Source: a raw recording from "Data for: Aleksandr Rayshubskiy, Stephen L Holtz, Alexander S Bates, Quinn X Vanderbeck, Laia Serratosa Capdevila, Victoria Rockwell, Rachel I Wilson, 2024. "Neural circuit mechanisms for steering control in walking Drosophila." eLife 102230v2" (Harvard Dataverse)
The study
The paper concerns neural control of steering in walking Drosophila. This deposit holds 177 two-photon trials of the central complex from four experimental and four control flies, apparently to compare pump puffs with and without P2X2 driven in P-EN1 neurons.

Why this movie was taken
It is one of many trials, not chosen for what it shows. Experimental fly 17, trial 3; living fly, inferred to be tethered on a ball. Inferred from labels: GCaMP6f (brighter when calcium rises) in E-PG compass neurons, and the ATP-gated channel P2X2 in P-EN1 neurons. Top: green is channel 1 (inferred GCaMP6f), magenta the red detector (source unknown). Bottom: green dF/F of the same field, black-red-yellow-white for 0 to 3.6; baseline is each pixel's 20th percentile. 250 frames, 0.2421 s each, 0 to 60.5 s. Inferred puffs at 3.6, 16.4, 31.0, 42.5 and 55.1 s; substance (presumably ATP), dose and site unrecorded. Each frame averages 3 volumes of 16 planes, so depths overlap; smoothed, no motion correction, so brain movement can alter dF/F. Neuropil, orientation and scale are not given; walking is not shown.

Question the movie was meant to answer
Does the level or position of the green calcium signal change over the trial, and does any change bear a consistent relation to the puff times?

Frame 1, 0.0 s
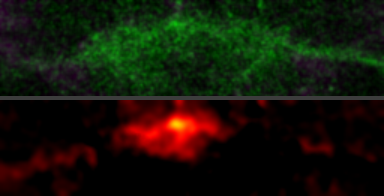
The E-PG compass neurons hold the fly's sense of heading. In other work, each E-PG neuron has dendrites in one wedge of the ring-shaped ellipsoid body and sends its axon to the protocerebral bridge. Recurrent excitation and broad inhibition leave one group of neighbouring wedges active, a "bump" that persists in darkness. P-EN1 neurons receive E-PG output in the bridge and project back to the ellipsoid body, offset by about a wedge, so unequal left and right P-EN1 activity pushes the bump around as the fly turns. P2X2 is a cation channel opened by ATP, which fly neurons do not normally respond to in this way. A puff onto P-EN1 cells should therefore depolarise them and may make the compass jump without a real turn.

Here, 3.6 s before the first puff, the E-PG population is already active in one restricted zone. GCaMP6f labels a broad, arched neuropil, probably the ellipsoid body, with a neurite bundle leaving one side. Calcium is raised in one patch, strongest near the crest of the arch and spreading mainly to one flank, while most of the opposite flank sits near its own baseline. That pattern fits a pre-existing heading bump, although overlapping depths hide its exact place on the ring.

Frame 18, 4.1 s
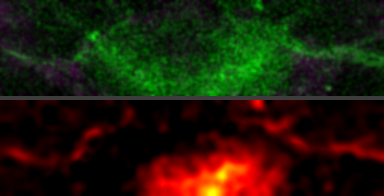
The E-PG bump moves twice, and only the second shift coincides with a puff. By 0.7 s, well before any puff, raised calcium has left the crest for one flank, brighter than before, as expected if the fly turned. It then slides further down that flank while fading, and by 3.4 s no clear bump remains. In other work, E-PG bump amplitude grows with turning speed (PMC5440168), so a fly that slows down is a possible cause here.

Calcium in the lower neuropil starts to rise by 3.9 s, and by 4.1 s, about 0.5 s after the inferred puff, a strong bump is centred there, toward the opposite flank. ATP-driven P-EN1 cells could have recruited these E-PG wedges, but a turn could do the same, and one puff cannot separate them. The raw GCaMP6f rises there too, so this is not just a baseline effect, whereas the thin dF/F lines along the neurites at 2.7-3.4 s accompany a small real displacement of the brain before any puff. The arch I described earlier was partly the activity pattern; the neuropil looks more like a ring cut off at its lower edge.

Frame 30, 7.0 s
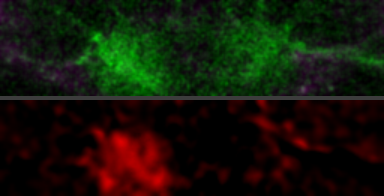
The E-PG compass activity wanes where the puff response appeared and is handed through the lower neuropil to the other flank. The bump in the lower neuropil keeps growing until 4.6 s, about 1 s after the inferred puff, when it is stronger on the side of the brighter neurite bundle, then drops sharply by 5.6 s. GCaMP6f's own decay probably slows the apparent fall, so E-PG firing may have dropped sooner. At 6.1 s calcium is weak and spread across the lower neuropil. At 6.3 s it forms two joined lobes, and by 6.6 s a compact bump occupies the flank away from the bundle, apparently the one active at 0.7 s. It is dimmer by 7.0 s. The raw signal shows the same switch.

Transient P-EN1 drive, wearing off so that the ring settles near its earlier heading, would fit this sequence. So would a turn and counter-turn; with walking not shown, this cannot be resolved. The passage through neighbouring lower wedges looks more like a quick sweep or handover than a jump to a distant heading, although the cut-off lower edge and GCaMP6f decay hide the details.

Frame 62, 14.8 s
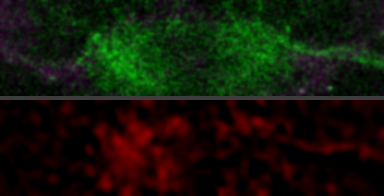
The E-PG compass now favours one heading zone for several seconds, while its activity rises and falls and once leaves that zone without a puff. The bump climbs the flank away from the brighter neurite bundle and is almost gone by 8.3 s, after faint calcium appears on both upper flanks at 8.0 s. By 9.0 s it is back on the far flank, where it fluctuates and spreads at times into the lower neuropil. At 12.6-12.9 s weak activity shifts to the bundle side, then returns through the lower neuropil, so that the far flank is strong again at 13.6 s. It is weak and patchy by 14.8 s. Raw GCaMP6f follows these changes.

Return to the same place suggests that the heading estimate survived the dips, perhaps as weak activity or through renewed sensory input; the excursion looks more like a brief turn and return. Changes in walking speed could alter bump amplitude, but walking is not shown. Because these swings fall between puffs, the collapse by 5.6 s need not mean that P-EN1 drive was wearing off. This flank gives a reference position for the puff at 16.4 s.

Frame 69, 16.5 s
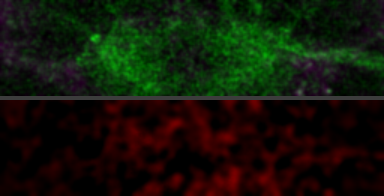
The E-PG compass enters the second puff with only a weak bump, still on its earlier flank. Calcium on the flank away from the brighter neurite bundle falls to scattered background by 15.3 s. It partly recovers there by 16.0 s, with a matching rise in raw GCaMP6f, and is fading again at 16.3 s, before the inferred puff. This renewed return to the same place again suggests a heading estimate kept at low amplitude, or one refreshed by sensory input. A nearly stationary fly could produce such weak activity, but walking is not shown.

At 16.5 s, only about 0.1 s after the puff, no compact bump stands out. Faint calcium in the lower neuropil lies near where the bump appeared after the first puff, but it barely exceeds the flicker between frames. GCaMP6f's rise time and the averaging of volumes probably make this too early to judge P-EN1 drive. The fading cannot be credited to the puff, because it had already begun.

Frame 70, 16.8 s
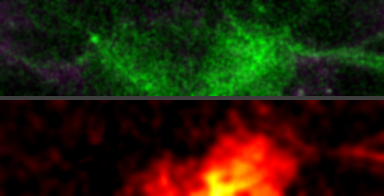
The second puff is followed by an abrupt gain of E-PG activity, at nearly the same place as after the first. Between 16.5 and 16.8 s, about 0.4 s after the inferred puff, a strong bump appears in the lower neuropil and the flank beside the brighter neurite bundle. Raw GCaMP6f brightens there and dims on the previously favoured flank, as expected if the newly driven wedges suppress the rest through broad inhibition.

Two similar responses at similar delays strengthen the case that P2X2-driven P-EN1 cells recruit these E-PG wedges. The weak bump beforehand may have made the ring easier to capture, but that is a guess. A turn startled by the puff could look alike, so control flies and walking records are needed. The bright spot beside the neuropil hardly moves, arguing against a large sideways shift, though a depth shift could contribute, including to the thin dF/F line along the bundle.

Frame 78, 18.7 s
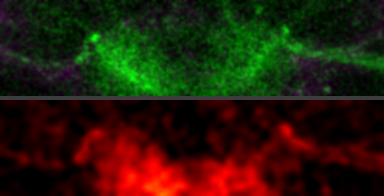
The E-PG response to the second puff peaks, then shifts back toward the flank away from the brighter neurite bundle. Calcium is strongest in the lower neuropil beside that bundle at about 17.0-17.5 s, roughly 0.6-1.1 s after the inferred puff. Activity then spreads across the lower neuropil, and the far side holds its signal longer as the bundle side fades. By 18.7 s the overall signal is much weaker and raw GCaMP6f favours the far flank.

The peak time and return direction resemble the first puff's, strengthening the link to puff timing. Decaying P-EN1 drive could release the ring to resume its earlier heading, though a turn and counter-turn remains possible. Like the first return, this one passes through a broad, two-lobed phase in the lower neuropil, here longer, which could be a handover or a drifting bump blurred by GCaMP6f decay. Neurites on both sides brighten transiently around 17.5-18.0 s, so a depth shift may contribute.

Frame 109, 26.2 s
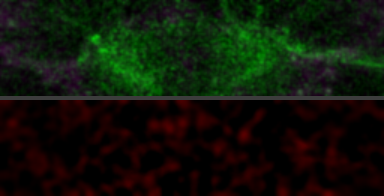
The E-PG compass completes its return to the earlier heading zone, then weakens into a faint bump that wanders without a puff. By 19.0 s, about 2.6 s after the inferred puff, the two-lobed activity has condensed into one strong bump on the flank away from the brighter neurite bundle, where raw GCaMP6f also brightens, and it is still there at 19.9 s. The first puff was likewise followed by a compact bump on this flank about 3 s later, so the sequence now repeats across two puffs.

The bump has collapsed by 21.1 s, leaving faint calcium in the lower neuropil. A weak bump is back on the far flank at 22.6-22.8 s. It then appears near the crest (23.1 s), on the bundle-side flank (23.6 s) and in the lower neuropil (24.1 s), and returns to the far flank at 24.3-25.0 s. Little remains by 26.2 s. These steps are close to the noise, but their order suggests one slow lap of the ring, as a turning fly would produce.

The far flank is therefore favoured, but at low amplitude it is not held firmly, and P-EN1 drive is not needed for return. Pauses in walking could explain the quiet periods. The neurite brightening near 18.7 s has faded too, which fits a passing depth shift or brief axonal calcium.

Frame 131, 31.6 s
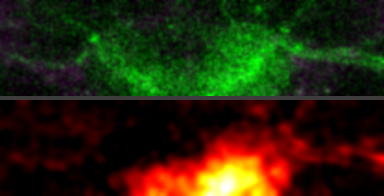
The E-PG compass responds to a third puff by building a strong bump in the lower neuropil on the side of the brighter neurite bundle, where the first two responses also appeared. Beforehand the weak bump wanders. Faint calcium near the crest at 26.7 s spreads to both flanks at 27.2 s, and at 27.5-27.7 s a modest bump sits on the bundle-side flank, with raw GCaMP6f brighter there, so the ring does not hold strictly to one heading between puffs. By 27.9 s the far flank leads again and stays faintly favoured until 30.6 s. At 30.9-31.1 s weak activity lies at the crest, opposite the coming response.

The lower neuropil is clearly rising by 31.3 s, about 0.3 s after the inferred puff, and at 31.6 s the bump far exceeds those fluctuations. Raw GCaMP6f brightens there and dims on the upper far flank, as broad inhibition would predict. The change from crest to lower neuropil within about a quarter of a second looks more like recruitment in place than a sweep. Three matching sites and similar delays make chance turns less likely, favouring P2X2-driven P-EN1 input, though a stereotyped startle turn remains possible. The bundle's brightening could be axonal calcium or a depth shift.

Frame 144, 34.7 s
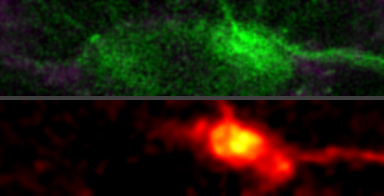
The E-PG compass gives its third puff response with familiar timing, but this time the bump leaves by the other route. Calcium in the lower neuropil peaks near 32.1 s, about 1.1 s after the inferred puff. By 33.0 s it has weakened but is still strong, and instead of passing to the far flank it climbs the flank beside the brighter neurite bundle without a break. It fills that flank by 33.8 s, and by 34.7 s it has tightened and moved toward the crest, about a quarter of the projected ring in 2 s; raw GCaMP6f changes with it.

A continuous sweep through neighbouring wedges is what a turn would produce, and the opposite direction from the first two returns would then mean an opposite turn. My idea that the ring simply relaxes to its earlier heading is weakened. P-EN1 drive may set the initial recruitment, while the fly's turning or sensory input decides where the bump goes next; this is a guess.

Beaded structures and neurites on both sides brighten around 32.1-32.6 s and fade by 33.8 s as the visible neuropil pattern changes. A puff-related depth shift may therefore contribute more than I allowed.

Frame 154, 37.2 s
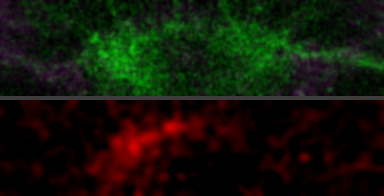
The E-PG bump weakens and travels over the crest, so activity ends up back on the far flank, away from the brighter neurite bundle. The bump holds strongly beside the bundle until 35.2 s, then shrinks toward the crest by 36.0 s and is only faint and patchy at 36.4-36.7 s. At 37.2 s, about 6 s after the third puff, modest calcium runs from the crest down the far flank, where raw GCaMP6f also brightens.

A return to the far flank now follows all three puffs, though later this time, by the opposite way around the ring and so far weakly. Passage through neighbouring wedges looks more like a drift than a jump, as a slow turn would produce; a weak bump pulled back by sensory input is another guess.

The neurite entering near the crest dims along with the bump while staying in place, which favours calcium in active E-PG neurites over sideways movement, though a depth shift is not excluded.

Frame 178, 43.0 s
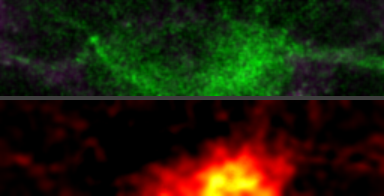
The E-PG compass answers the fourth puff as it did the first three, this time from near silence. The bump first re-forms on the far flank, away from the brighter neurite bundle, at 37.8-38.1 s, shrinks toward the crest at 38.4-38.6 s, and is strongest on the far flank again near 39.6 s. This return is firmer than at 37.2 s, though still moderate. Only patchy calcium is left by 40.3 s. A faint rise beside the bundle around 41.1 s is gone by 42.0 s.

Faint calcium is rising in the lower neuropil by 42.8 s, and at 43.0 s, about 0.5 s after the inferred puff, a strong bump occupies it, mainly on the bundle side; raw GCaMP6f brightens there too. Four matching responses make P2X2-driven P-EN1 input likelier than chance turns, but a startle turn still needs controls. All four puffs met a weak ring, so the movie has not shown whether this drive can displace a strong bump. A depth shift alone would not readily explain so localised a rise.

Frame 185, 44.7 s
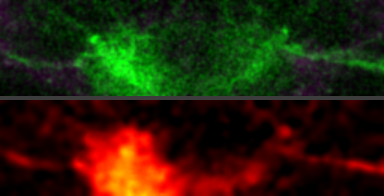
The E-PG compass peaks about 1.0-1.2 s after the fourth inferred puff, then hands its activity to the far flank faster than before. The bump in the lower neuropil, mainly beside the brighter neurite bundle, is strongest at 43.5-43.7 s. By 44.2 s it is fading there while calcium rises across the lower neuropil; two lobes are nearly matched at 44.5 s, and the far-flank bump dominates by 44.7 s. Raw GCaMP6f switches too.

All four puffs now share a far-flank return, here only about 2.2 s after the puff. The new lobe climbs that flank as it grows, which fits a quick sweep through lower wedges, but GCaMP6f's slow decay could also make a jump look two-lobed. Waning P-EN1 drive, sensory input or a counter-turn could each pull the bump back.

Bead-like neurites beside the bundle brighten with the nearby bump and dim as it leaves, without moving, suggesting E-PG calcium; the line on the opposite side, brightening before its flank does, keeps a depth shift possible.

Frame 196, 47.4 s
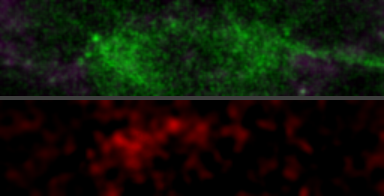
The E-PG compass finishes its switch to a single heading, holds it for about two seconds with a brief dip and recovery, then falls abruptly quiet. By 45.2 s, about 2.7 s after the fourth inferred puff, the residual activity in the lower neuropil and bundle side has cleared and the far-flank bump has tightened and climbed that flank. This is what winner-take-all inhibition would produce once P-EN1 drive wanes. The bump dims by about 45.8 s but strengthens again at 46.2-46.7 s in the same place, so E-PG neurons there are being re-excited rather than showing only the indicator's decay.

By 47.4 s only faint calcium remains, from the far flank toward the crest, and raw GCaMP6f dims on that flank. So fast a fall suggests that E-PG firing stopped abruptly. Activity was also weak roughly 5 s after the first two puffs, but similar silences occurred without one; a pause in walking could explain this.

The bundle's dF/F line persists beside quiet neuropil and fades with the far-flank bump. It could reflect E-PG axons from those active wedges, or a small depth shift.

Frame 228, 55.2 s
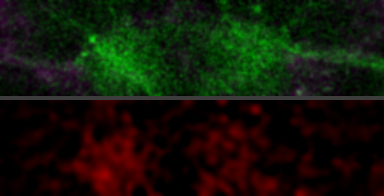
The E-PG compass stays in a low-activity state through this puff-free stretch, with a weak bump that drifts around the ring before it favours the far flank again. Calcium lies near the crest at 48.6 s and on the far flank at 49.1-49.3 s, then is diffuse in the lower neuropil by 50.1-50.3 s. At 51.0-51.3 s it is strongest low on the bundle side, where the puff responses appear, but far weaker than after any puff, with a second faint lobe on the far side. By 53.9 s a modest bump runs from the far flank toward the crest, and raw GCaMP6f brightens on that flank while the bundle side dims.

So the far flank is a preferred heading rather than a fixed one. At low amplitude the ring may hold its position poorly, or the fly may be turning slowly. Thin neurites on both sides light up in dF/F for a moment at 49.3 s without a puff or a strong bump, most simply a brief brain movement.

At 55.2 s, essentially at the fifth inferred puff, calcium is weak on both flanks. GCaMP6f decay makes it likely that E-PG firing fell before the puff, and it is too early to judge P-EN1 drive. The ring again meets the puff weakly active, so displacement of a strong bump remains untested.

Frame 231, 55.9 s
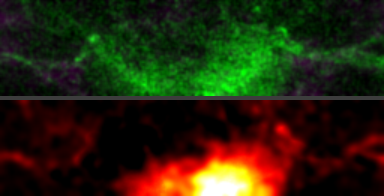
The E-PG compass answers the fifth puff like the other four, and here the onset is well resolved. By 55.4 s, about 0.3 s after the inferred puff, calcium rises faintly across the lower neuropil. At 55.6 s it is strong there, and by 55.9 s it is strongest beside the brighter neurite bundle. Raw GCaMP6f brightens there and dims on the upper far flank.

Several lower wedges light up almost together before one side dominates, which looks more like recruitment in place by P-EN1 drive, sharpened by inhibition, than a bump carried over from the far flank. GCaMP6f's rise time could hide a very fast sweep.

Five responses out of five, at one place and within about 0.6 s, make coincidence unlikely; a puff-startled turn still needs the control flies. Thin neurites on both sides and a looped process above the bundle also become clearer, so a small depth shift probably accompanies the puff, though it would not explain so strong a local rise.

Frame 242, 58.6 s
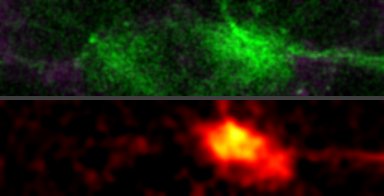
The E-PG compass peaks about 1.3 s after the fifth inferred puff, then carries its activity up the bundle-side flank instead of handing it to the far flank. Calcium is strongest in the lower neuropil at 56.4 s and splits into two lobes at 56.9 s. Here the far-side lobe fades by 57.3 s. The remaining activity weakens, climbs the bundle-side flank by 58.1 s, and regrows by 58.6 s into a compact bump toward the crest, where raw GCaMP6f also brightens.

The third puff took a similar course, so the recruitment site is consistent but the later path is not. P-EN1 drive probably sets the first, and turning or sensory input the second. The regrowth, 3.5 s after the puff, is unlikely to be direct drive.

Neurites on both sides and the looped process brighten at 56.4-56.9 s, then fade, so a depth shift may exaggerate the two-lobed phase. The neurite near the crest brightens with the new bump, as expected for E-PG calcium.

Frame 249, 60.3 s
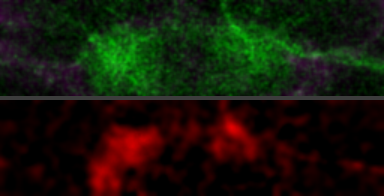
The E-PG bump leaves the bundle-side flank and reaches the far flank over the crest, so the fifth puff also ends in a far-flank return. The bump holds until 58.8 s, then weakens by 59.0 s as calcium extends along the crest, and is faint by 59.3 s. Weak crest activity persists, with a brief revival beside the neurite near the crest at 60.0 s. By 60.3 s, about 5.2 s after the inferred puff, a moderate far-flank bump leads, and raw GCaMP6f brightens there too.

The third puff's return also crossed the crest, whereas the first, second and fourth passed through the lower neuropil, the opposite way around the ring. The last step is abrupt, so drift may have ended in a jump.

Across the trial, only recruitment in the lower neuropil is tightly tied to puffs. The far flank is revisited without them, probably through sensory input or turning. Walking records and control flies must separate P-EN1 drive from startle.

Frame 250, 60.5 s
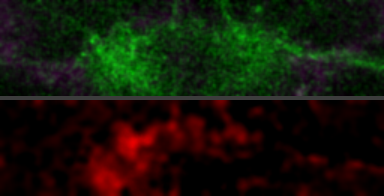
The E-PG compass ends the trial still favouring the far flank, about 5.4 s after the fifth inferred puff, with modest activity. Calcium there persists in two patches, and raw GCaMP6f remains bright on that flank, so the return noted at 60.3 s lasts at least one more frame. The competing focus beside the neurite near the crest dims and breaks up. That fits inhibition from the leading wedges, or simply GCaMP6f decaying after firing stopped there.

Faint calcium now links the far flank to the crest, so the jump I suggested for the last step is less secure: a weak, broad bump spanning neighbouring wedges could look the same. These links barely exceed frame-to-frame flicker, and a second thin neurite above the crest becomes clearer, so a small depth shift may contribute. The recording stops before showing whether this heading holds or fades, as it did after earlier returns.

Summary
E-PG neurons encode heading as one active zone, or bump, probably here in the ellipsoid body. In other work, recurrent excitation and inhibition sustain it, and P-EN input moves it (PMC5440168). The bump began near the crest (0.0 s), moved to one flank by 0.7 s and had faded before the first puff. Between puffs, weak E-PG calcium repeatedly rose, fell and wandered, most often on the flank away from the brighter neurite bundle (9.0-12.4, 13.6, 25.0, 53.9 s) but at times on the bundle side (12.6-12.9, 27.5 s). After each of five puffs, strong calcium appeared in the lower neuropil, stronger on the bundle side every time, and peaked about 1 s later (near 4.6, 17.0-17.5, 32.1, 43.5-43.7 and 56.4 s). This fits ATP-driven P-EN1 neurons recruiting particular E-PG wedges. Activity later returned to the far flank: by 6.6, 19.0 and 44.7 s through the lower neuropil, but only by about 37-38 and 60.3 s after climbing the bundle-side flank. At 60.5 s a modest far-flank bump remained.

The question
Yes: both level and position change, and one change follows the puffs consistently. Lower-neuropil calcium was rising within about 0.4 s and high within about 0.6 s of all five (4.1, 16.8, 31.6, 43.0, 55.6 s). Weak activity just before (3.4, 16.5, 30.6, 42.0, 55.2 s) makes the rises clear, and raw GCaMP6f rises too. Other changes are not puff-locked: the bump also moves, fades and revives between puffs, and far-flank returns vary in delay and route. Another trial of this fly repeats the result at the same site after all five of its puffs. In one trial of a control fly without the P-EN1 driver, only one of ten puffs was followed by a comparably large rise. This favours P-EN1 drive, but one differently framed control trial is thin evidence. Without walking records, more controls or confirmed puff contents, a startle turn cannot be excluded; brain movement may add to the signal.

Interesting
1. The E-PG bump returned to the far flank after every puff and also without puffs. The ring may retain a weak heading memory, or sensory input or turning may restore it. The recurrence is clear; its cause is uncertain. Compare returns in darkness and with a rotated visual cue, while recording walking.

2. The return took opposite ways around the ring. After puffs one, two and four, activity passed through the lower neuropil; after three and five, it swept up the bundle-side flank and crossed the crest (33.0-37.2, 57.3-60.3 s). Turning direction or nearly balanced left and right P-EN1 drive might decide. Confidence is moderate, because five puffs are few and the lower edge is cut off. Image the whole ring and relate bump rotation to turning over many puffs.

3. All five puffs here met a weakly active ring, so this movie does not show whether the drive can displace a strong bump. In this fly's other trial, one puff met a clear far-flank bump, which vanished as the lower neuropil lit up within about 0.5 s. Low activity is therefore probably not required, but that is a single case. Trigger puffs on measured bump amplitude and compare displacement.

